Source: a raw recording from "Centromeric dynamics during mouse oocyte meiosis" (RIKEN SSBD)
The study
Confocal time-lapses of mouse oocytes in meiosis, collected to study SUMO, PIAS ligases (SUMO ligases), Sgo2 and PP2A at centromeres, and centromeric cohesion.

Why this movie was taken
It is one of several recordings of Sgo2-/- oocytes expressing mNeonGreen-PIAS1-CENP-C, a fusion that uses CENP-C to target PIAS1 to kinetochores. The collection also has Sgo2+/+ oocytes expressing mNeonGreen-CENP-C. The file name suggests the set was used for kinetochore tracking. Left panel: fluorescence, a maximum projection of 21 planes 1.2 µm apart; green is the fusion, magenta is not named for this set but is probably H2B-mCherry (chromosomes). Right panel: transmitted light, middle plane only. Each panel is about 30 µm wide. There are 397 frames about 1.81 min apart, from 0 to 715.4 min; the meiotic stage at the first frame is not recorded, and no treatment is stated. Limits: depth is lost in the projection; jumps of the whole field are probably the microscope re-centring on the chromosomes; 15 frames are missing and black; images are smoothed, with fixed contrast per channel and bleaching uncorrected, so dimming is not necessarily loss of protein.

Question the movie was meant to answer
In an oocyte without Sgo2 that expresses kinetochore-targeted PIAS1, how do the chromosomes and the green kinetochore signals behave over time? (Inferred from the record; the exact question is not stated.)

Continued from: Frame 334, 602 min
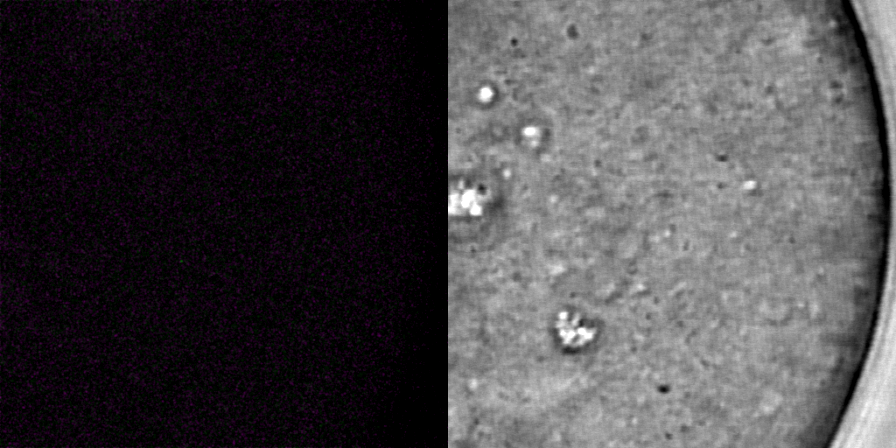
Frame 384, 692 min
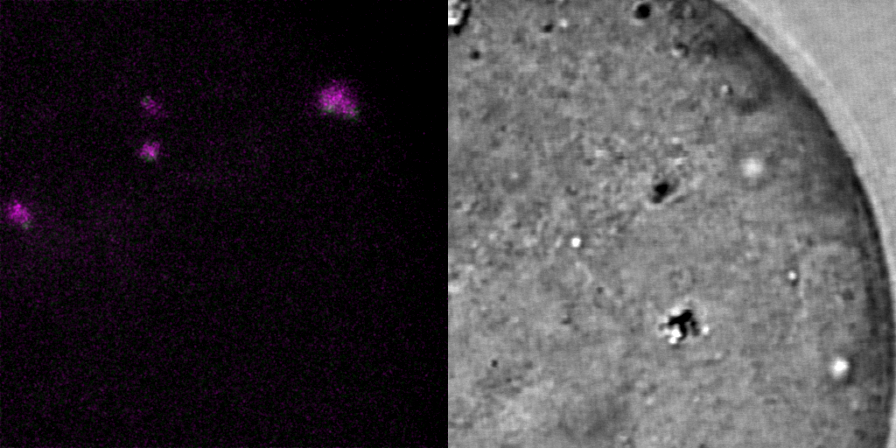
The oocyte still holds condensed chromosomes in scattered pieces nearly nine hours after anaphase I, with no second metaphase plate and no nucleus visible in the sampled part. A large cortical body returns by 611 min and is followed, apart from short losses at the field edge, to 692 min. Smaller ones are glimpsed at 616–618 and 641 min and stay in view from about 667 min; by 677 min four bodies lie in a loose line spanning about 20 µm. They were probably uncovered as the sampled region shifted, not newly formed. Their condensation fits sustained M-phase activity, as in metaphase II arrest. Their dispersal extends the earlier evidence that sisters separated without Sgo2 and could not biorient.

The bodies also shift relative to one another between 677 and 692 min: the two end bodies move about 2 µm farther apart, while the middle pair draws closer. One of that pair fades, probably by leaving the imaged depth. Weak spindle forces or cytoplasmic flow could explain the movement.

The large body carries two PIAS1-CENP-C foci, often 2 µm or more apart before 656 min and about 1 µm apart later, and two to three times the chromatin of the smallest bodies. It is therefore probably a dyad, joined chromatids or an undivided bivalent remnant. The smallest bodies show single foci, as free chromatids would. Polar-body chromosomes cannot be fully excluded.

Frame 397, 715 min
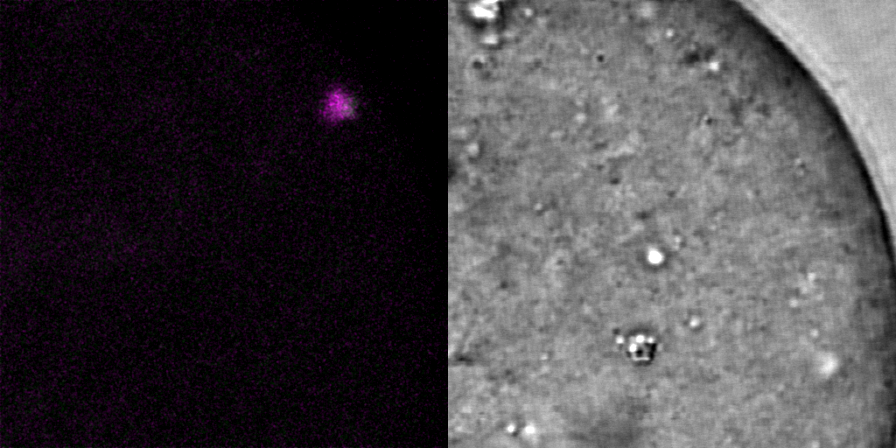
The oocyte ends the recording with its chromatin still condensed and dispersed, without a visible second plate, nucleus or furrow, as expected for sustained M-phase without biorientation. Between 692 and 699 min, the middle pair of bodies moves about 2 µm closer to the large cortical body and away from the opposite end body, so the pieces remain mobile, carried by residual spindle forces or cytoplasmic flow.

By 701 min, three of the four bodies have vanished together. The cytoplasmic landmarks change by 705 min, so the sampled region or depth probably shifted; nothing suggests degradation or decondensation.

The remaining body stays a few micrometres inside the cell edge, moving with it, and may be tethered in the cortex. Its faint PIAS1-CENP-C signal stays mostly on its cortical side and is resolved as two foci nearly 2 µm apart at 705 min, suggesting the fusion still binds kinetochores. Its changing outline fits a tumbling dyad, chromatid cluster or undivided bivalent remnant. A polar-body origin remains possible, and premature sister separation is inferred from the earlier scatter, never directly seen.

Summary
In meiosis I, cohesin and crossovers hold homologs together as bivalents while spindle microtubules pull their kinetochores apart. From 0 to 76 min the bivalents congressed in prometaphase, gaining tension, and one straggler moved in kinetochore-first at up to about 2 µm/min, probably without docking. By 155 min a bipolar spindle had formed, with two chromosomes outside the group. The plate began to split at 168 min, was in two sets by 170 min, probably after separase cut arm cohesin, and a furrow ingressed by 179 min. As homologs parted, PIAS1-CENP-C spread along the chromosome arms for over an hour. The retained chromosomes skipped decondensation, packed together until about 210 min, then opened. They stretched to nearly 18 µm by 240 min, probably as spindle II assembled, while the fusion returned to foci (231–251 min). From 247 min they broke apart, and by 271–300 min many small bodies carried single foci. They regrouped without forming a plate, surrounded an empty area at 331 min, then left view from 345 min. Condensed pieces reappeared at 587–598 min and from about 611 to 715 min, some near the cortex, suggesting sustained M-phase.

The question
The movie answers it partly. Homologs largely aligned and separated in meiosis I (168–179 min), with PIAS1-CENP-C foci at opposite bivalent ends, then mostly leading the separating sets. Afterwards no second plate was seen; many chromosomes scattered as single-focus bodies (271–331 min), as expected if unprotected sister chromatids lose cohesion at anaphase I (PMC5612927). Kinetochore-targeted PIAS1 therefore did not visibly restore a metaphase II plate without Sgo2. However, no sister pair was seen parting, some bodies kept two foci, including a large one followed to the end, and most chromosomes were out of view from 361 min. Without a matched Sgo2-/- control lacking PIAS1, the fusion's own effect cannot be judged.

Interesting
1. Anaphase I began with two off-plate chromosomes, and the larger probably entered the retained set undivided. Meiosis I is known to tolerate rare misaligned bivalents (PMC3898714). Sgo2 normally promotes biorientation but also helps silence the checkpoint (PMC3816256), so its loss could cause the misalignment yet should not hasten anaphase. Confidence is high for misalignment, moderate for the retained bivalent, low for cause. Test with Mad2 imaging and securin destruction, against Sgo2+/+ oocytes.

2. The fusion's arm signal, relative to the chromatin marker, doubled within about 10 min of anaphase onset, stayed high for roughly an hour and was back to its starting level by 251 min. Low CDK1 activity between the divisions may let it bind general chromatin. Confidence is high for the change, low for cause. Image a CDK1 sensor with the fusion, and compare CENP-C without PIAS1 through anaphase.

3. The retained set stayed compact until about 220 min and broke apart from 247 min, as the fusion left the arms. Cohesion may end at anaphase I while spindle II supplies the force that disperses chromatids. Confidence is moderate. Image Rec8 and tubulin together; depolymerising microtubules after anaphase I should prevent scatter if this is right.

